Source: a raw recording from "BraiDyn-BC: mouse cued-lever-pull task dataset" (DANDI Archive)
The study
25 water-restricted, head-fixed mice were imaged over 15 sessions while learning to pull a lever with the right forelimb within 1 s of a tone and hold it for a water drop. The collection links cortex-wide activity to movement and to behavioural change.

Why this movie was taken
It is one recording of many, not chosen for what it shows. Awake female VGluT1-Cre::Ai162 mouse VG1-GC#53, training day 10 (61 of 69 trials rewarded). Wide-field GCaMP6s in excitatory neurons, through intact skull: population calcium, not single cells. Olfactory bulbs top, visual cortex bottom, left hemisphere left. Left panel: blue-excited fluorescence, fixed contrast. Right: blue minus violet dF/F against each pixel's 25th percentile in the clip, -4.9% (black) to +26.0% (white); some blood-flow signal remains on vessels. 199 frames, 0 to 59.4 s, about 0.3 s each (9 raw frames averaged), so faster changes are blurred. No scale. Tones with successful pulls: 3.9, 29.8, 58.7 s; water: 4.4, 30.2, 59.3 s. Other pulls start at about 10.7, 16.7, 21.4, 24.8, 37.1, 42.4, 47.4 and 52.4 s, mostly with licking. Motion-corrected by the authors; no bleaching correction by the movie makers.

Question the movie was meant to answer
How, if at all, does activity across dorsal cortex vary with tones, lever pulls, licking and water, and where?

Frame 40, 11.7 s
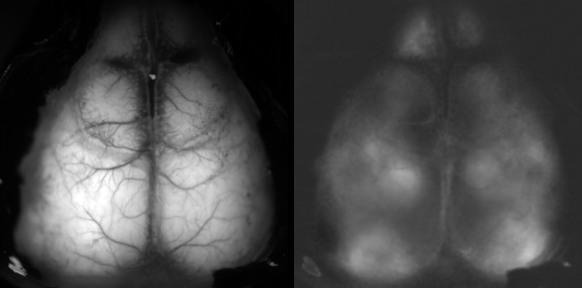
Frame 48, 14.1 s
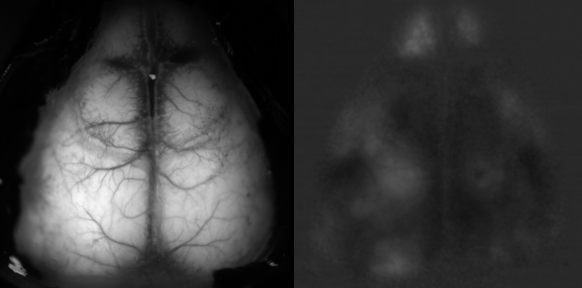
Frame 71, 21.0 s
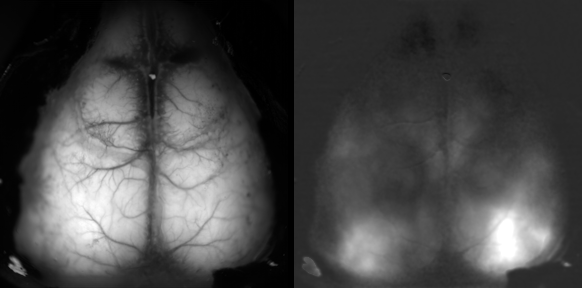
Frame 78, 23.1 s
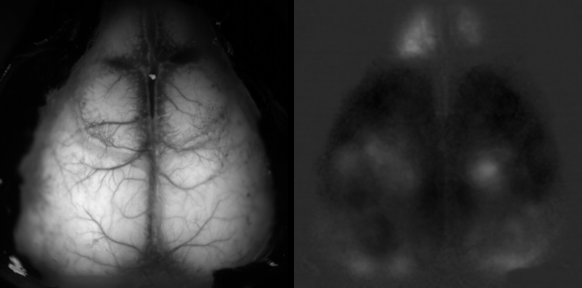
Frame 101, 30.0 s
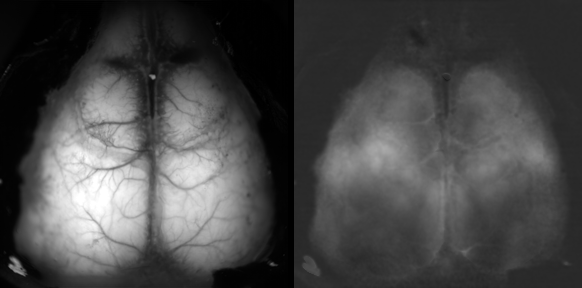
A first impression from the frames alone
One fixed right-hemisphere spot shuts off first after one pull and last after another. At 13.5 s the right limb patch has a small hole in its middle. The hole is still visible at 14.1 s, and by 15.0 s it is an isolated spot below reference while the left limb area shows no matching spot. At 23.1 to 23.7 s what looks like the same place is the opposite: the last compact active spot in a cortex mostly below reference. The notes describe the active patch but not the hole. A unit smaller than the limb field seems to switch off on its own. Focal inhibition, a limb-specific change in posture or feedback, or adaptation after strong drive could explain it. A local blood-volume change is the main alternative. The position match is judged by eye on contact sheets.

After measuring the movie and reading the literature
A limb patch dips and lingers, one-sidedly
In one mouse, a small fixed patch of right limb cortex sank slightly below its surroundings after one lever pull and stayed active longest after another, but it did not switch off early; the lingering is common on three days, the dip is rare, and unequal limb movement is a likely but untested cause.

Around each lever pull both limb fields of this mouse's cortex brighten and then fall. The finding says one right-hand spot shuts off first after one pull and last after another.

Two parts of that fail. First, the spot does not shut off early: in 10 of 10 pulls it crosses half-fall within 0.11 s of its ring, and in the named event the left side crosses slightly sooner. Second, the pinhole seen at 13.5-14.1 s is not there in blue alone; its depth depends on the violet subtraction, so it may partly come from the projection of two channels into one.

What remains is real. In frames 49-53 the spot lies 0.9-1.6% below its ring with no match on the left, as strongly in blue. In frames 76-80 the same place is the brightest compact patch; the two blobs share 81% of the smaller one. The dark level is the patch's ordinary floor, reached in 14 of 199 frames.

In the same mouse, one-sided bright spots of at least three frames occur 2, 4 and 6 times in the day-10, day-9 and day-6 clips, and one-sided dips 2, 0 and 1 times. So lingering repeats in 2 of 2 other movies and the dip in 1 of 2. Few of 55-56 control sites match the bright counts. But the right-left correlation of local contrast is ordinary in two of three clips, and the left site was only the mirror of a chosen right peak, which flatters right-only counts. A second mouse had no such dip; two movies could not be tested.

The simplest reading is a limb sub-field with somewhat high gain plus limb drive that varies from pull to pull. The activity pattern is seen; the limb, its movement and any inhibition are untested, since no hindlimb video or limb map is available. Gain alone is a serious rival: dips nearly as deep follow three other pulls. Adaptation fits poorly, as dip depth does not follow peak height.

Averaging nine raw frames hides differences under 0.3 s, so a small true lead could be missed. The percentile baseline cannot make a spot of both signs, and blue ratioed to frames 55-56 still shows the dip. The clips are one minute each, so rates are rough; thresholds were ours.

The source text and captions read do not report this. Limb-driven compact S1 activity is known (PMC10097678). What is left as new is a small one-mouse example.

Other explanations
(1) Blood flow or correction. For: pinhole of frames 46-48 absent in blue, violet contrast there follows patch violet signal at r=-0.91. Against: 49-53 and 76-80 present in blue; patch violet and activity explain 11% of the pinhole contrast. About 45% for the pinhole; 5% for the later dip and bright spot. (2) Only higher gain, so the spot overshoots and undershoots, with no separate drive. For: r=0.988; the dip nearly repeats after other pulls (-1.11, -1.15, -1.27 after the 29.7, 37.1, 42.4 s pulls). Against: gain alone leaves -1.45% at frame 51 and +3.8% at 77. About 20%. (3) Focal inhibition. Against: ordinary floor, no early fall; but excitatory calcium cannot exclude it. About 10%. (4) Adaptation. Trough contrast does not simply follow peak: peak 20.1% gave -1.11, 14.8% gave -1.62, 14.7% gave +0.16, 9.6% gave -1.27. About 7%. (5) Percentile baseline, averaging, clip choice: see full report; under 3%.

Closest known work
Nearest opened: PMC10097678 (passages), wide-field and two-photon study of forelimb proprioception in mouse S1. Same: a compact S1 limb field driven by its limb. Differs: passive forelimb displacement; no post-pull dip in the passages read. PMC5328594 (opened, passages): forelimb and hindlimb S1 treated as separate mesoscopic areas, checked by limb stimulation. Differs: no pull task. PMC12119086 (not opened; abstract): haemodynamic occlusion, relevant to the pinhole. PMC7179949 (not opened; abstract): demixing wide-field movies into local components. Left as new: only the one-sided dip and lingering after single pulls in this mouse.

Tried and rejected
Early shut-off: rejected, 10 of 10 pulls. Whole event as correction artefact: rejected for frames 49-53, open for 46-48. Special independence from the left side: not supported in 2 of 3 same-mouse movies by the control-site test. Pinholes as a specific sign: rejected; an automatic search finds them in all awake movies and on the left (frames 19-21 near 103,175, contrast about -1.0), often at fixed places. Automatic patch search failed in VG1-GC#129 and the anaesthetised movie. No physical size: no scale.

